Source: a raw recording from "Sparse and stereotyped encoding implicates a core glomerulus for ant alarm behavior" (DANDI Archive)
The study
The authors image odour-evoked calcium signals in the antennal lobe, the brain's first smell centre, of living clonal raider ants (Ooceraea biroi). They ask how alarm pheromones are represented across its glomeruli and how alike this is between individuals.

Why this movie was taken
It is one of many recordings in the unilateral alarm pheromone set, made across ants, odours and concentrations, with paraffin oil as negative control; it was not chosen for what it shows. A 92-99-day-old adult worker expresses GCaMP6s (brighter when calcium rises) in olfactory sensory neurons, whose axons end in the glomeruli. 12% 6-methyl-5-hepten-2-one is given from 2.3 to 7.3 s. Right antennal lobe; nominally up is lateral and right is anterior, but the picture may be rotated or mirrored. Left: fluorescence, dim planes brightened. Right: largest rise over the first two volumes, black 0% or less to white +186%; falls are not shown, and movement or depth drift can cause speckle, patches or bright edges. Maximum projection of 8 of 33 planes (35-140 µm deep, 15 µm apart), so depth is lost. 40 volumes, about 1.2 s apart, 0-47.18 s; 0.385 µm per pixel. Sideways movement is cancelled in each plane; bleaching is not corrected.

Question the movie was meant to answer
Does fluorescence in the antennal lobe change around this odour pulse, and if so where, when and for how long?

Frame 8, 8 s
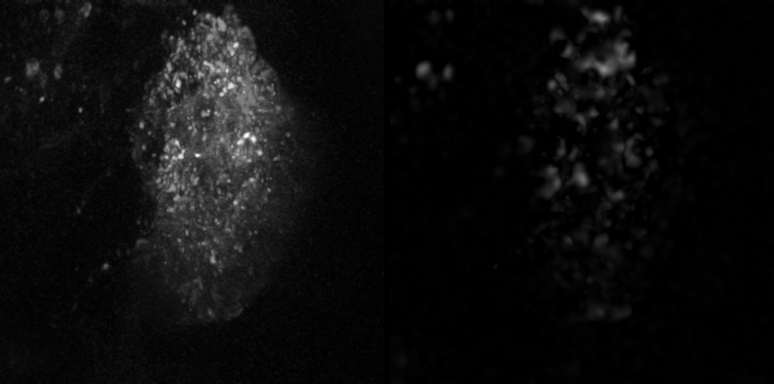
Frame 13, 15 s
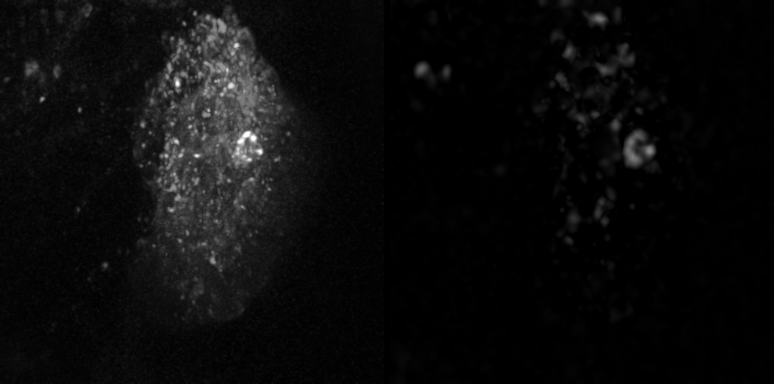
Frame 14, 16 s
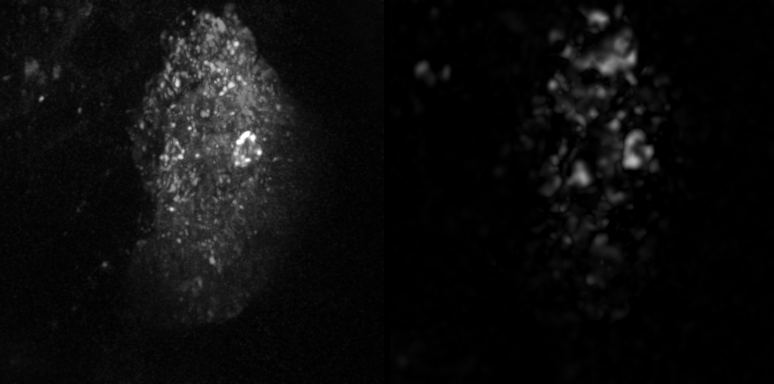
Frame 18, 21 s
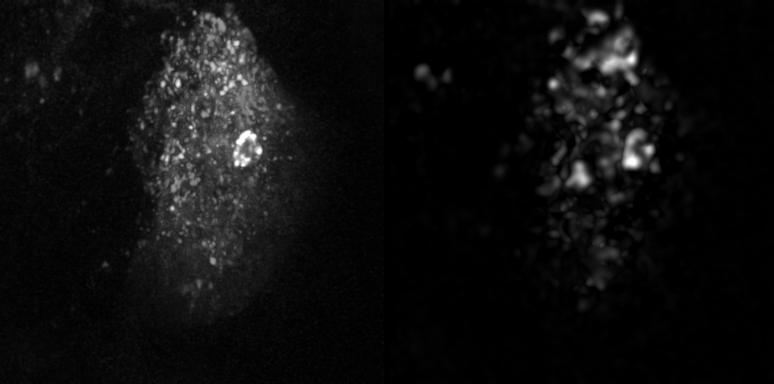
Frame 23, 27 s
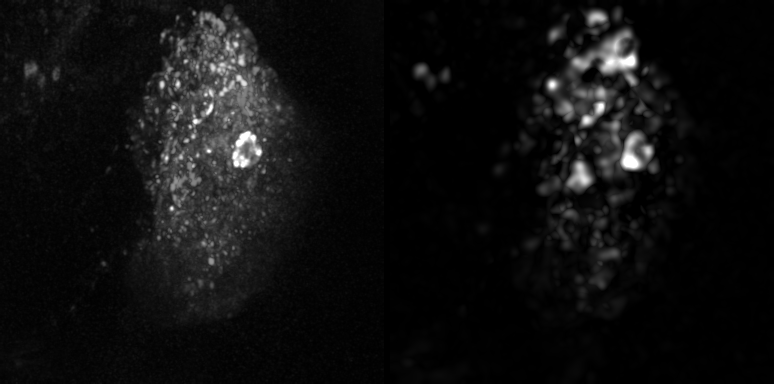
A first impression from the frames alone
One glomerulus gains calcium after the odour ends and holds it for over 30 s. Frames: the ring is a faint arc at 8 s, clear by 10-12 s and nearly closed by 15 s. It grows to a plateau near 27-31 s and is still the brightest rise at 40, 42 and 47 s, when other regions collapse. Known: GCaMP6s decays over seconds at most, so a plateau needs continued calcium entry if it is calcium. Inference: pheromone lingering at the antenna, receptors that keep firing, or altered presynaptic inhibition could each sustain it. The growth for about 20 s after the nominal offset is the unexplained part. According to the notes, a repeat trial shows the same site and delay.

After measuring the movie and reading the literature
An alarm-odour glomerulus stays lit long after the odour
In one raider ant given a 5-second puff of an alarm-related odour, a cluster of smell-nerve endings brightened mostly after the puff and stayed bright for at least half a minute, in both trials examined; one of three other ants clearly showed a similar lasting, but faster-starting, response, and the cause is untested.

Missing tests first: no paraffin-oil movie, no full 33-plane stack, no odour trace at the antenna. The cause is therefore untested.

A 5 s pulse of 6-methyl-5-hepten-2-one (MHO) was given to a raider ant whose olfactory sensory neurons carry GCaMP6s. One ring of axon terminals, probably one glomerulus, brightens and stays bright. It is only 5-15% up during the nominal pulse, 30% at 9.7 s, 50% at 13 s, about 115% at 27-31 s and still 56-82% up over the last four volumes, while the rest of the lobe dims by about 17%. 6 of 6 terminals brighten in place.

Depth drift is severe and peaks with the ring. Comparing early and late frames with matching surroundings, the ring is 1.36 times brighter; 200 control discs average 0.90 and none exceeds 1.01. Those late frames fall at 14.5-19.4 s, so they prove the rise. Persistence rests on single matched pairs, such as 7.3 s against 47.2 s, 1.11 to 1.61. The growth between 20 and 31 s has no depth match and may be drift; clipping flattens the plateau. Several other late patches look like drift. The maximum projection of 8 of 33 planes makes depth shifts matter, but it affects the control discs equally.

In the second trial of this ant the ring repeats: half-rise 15.7 s against 14.5 s, drift-matched ratio 1.46, end at 91% of peak. Among three other ants, one clearly shows a lasting response, but it is half up by 8.5 s. One has a ring already bright and saturated before odour, and one drifts heavily; both are equivocal. So the lasting response is clear in 2 of 4 ants and slow build-up in 1 of 4. In the same ant, 4-methyl-3-heptanone drives a neighbouring glomerulus that peaks at 12 s and falls to a third, one trial at another dose.

What sustains it? Indicator kinetics cannot (established knowledge). Part of the delay is probably plumbing, since the group's later paper treats frames 1-5 as baseline. Lingering odour and a slowly deactivating receptor are equally likely; presynaptic modulation is possible.

The nearest paper opened reports prolonged and off responses in fly sensory axons; the same group reports slower decline of another odour's response in an ant alarm glomerulus. The source paper could not be opened and probably plots responses to MHO. I call this a confirmed event, a new case of a known kind, with its mechanism open.

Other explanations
1. Axial drift, 12%. For: marked drift peaking with the ring; other late patches (top of lobe; x=192, y=177) follow the same course in all three movies of this ant, including the other odour, and jump together. Eight planes 15 um apart under a maximum projection make a 20-um object sensitive to depth. Against: matched ratios 1.36 and 1.46 versus 0.90-0.91 +/- 0.05. It does explain part of the amplitude.
2. Odour lingering in line, parafilm or antenna, 33%. For: no odour trace; same odour at the same dose rises at different speeds in two ants. Against: 4-methyl-3-heptanone, at higher dose, decays in this ant, but it is another chemical and one trial.
3. Slow receptor deactivation, 33%. For: time course differs between odours and glomeruli. Against: onset speed differs between ants; no receptor recording.
4. Presynaptic inhibition or calcium stores, 18%. For: fly work shows terminal calcium can depart from firing. Nothing here tests it.
5. Spontaneous or state-dependent activity, 4%. For: 16003056 has a bright ring before odour. Against: matching timing in 2 of 2 trials.

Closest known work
Nearest, PMC5960692 (opened), Luedke et al. 2018, Drosophila: 'prolonged' and 'off' are common categories among ORN-axon calcium responses (medians 27% and 44%) with PID-checked pulses; most positive responses return to baseline within the 20 s recording. Same: terminal calcium outlasting the pulse. Differs: species, shorter, post-odour ORN patterns not reproducible between trials. 
PMC11265976 (opened), Hart et al. 2024: same species and method; 3-hexanone responses in PGb of old ants peak lower and decline more slowly. Differs: other odour, no post-pulse build-up, no MHO data.
PMC6581506 (opened): fly ORN terminal calcium stays sustained while firing adapts, but under continuing odour.
PMC3226658 (search abstract only): calcium stores shape fly ORN terminals.
PMC9941220 (opened): alarm pheromone of this species; no match for MHO, glomeruli or calcium.
Left as new, unless the unread source has it: one glomerulus in one ant, 2 of 2 trials, with slow build-up and about 40 s persistence after MHO.

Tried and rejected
Pure focus artefact: rejected for the rise by depth-matched frames. Growth from 20 to 31 s in the main movie: withdrawn as unproved, no depth match. Duplicate or spliced frames: none. Bleaching: wrong direction. Other late bright patches as further slow glomeruli: rejected as mainly drift. Strictly post-offset onset: rejected. Slow build-up as a general MHO response: rejected, 15994278 is fast. The partial ring in 15996423 as the same glomerulus: open, terminal pattern differs. Projection: maximum over 8 of 33 planes loses depth, so two stacked structures cannot be excluded, and the right panel's maximum dF/F favours upward noise and drift; both apply equally to the control discs, which did not rise. Plane-wise gain up to 5-fold was described as part of the rendering and does not by its description vary in time.

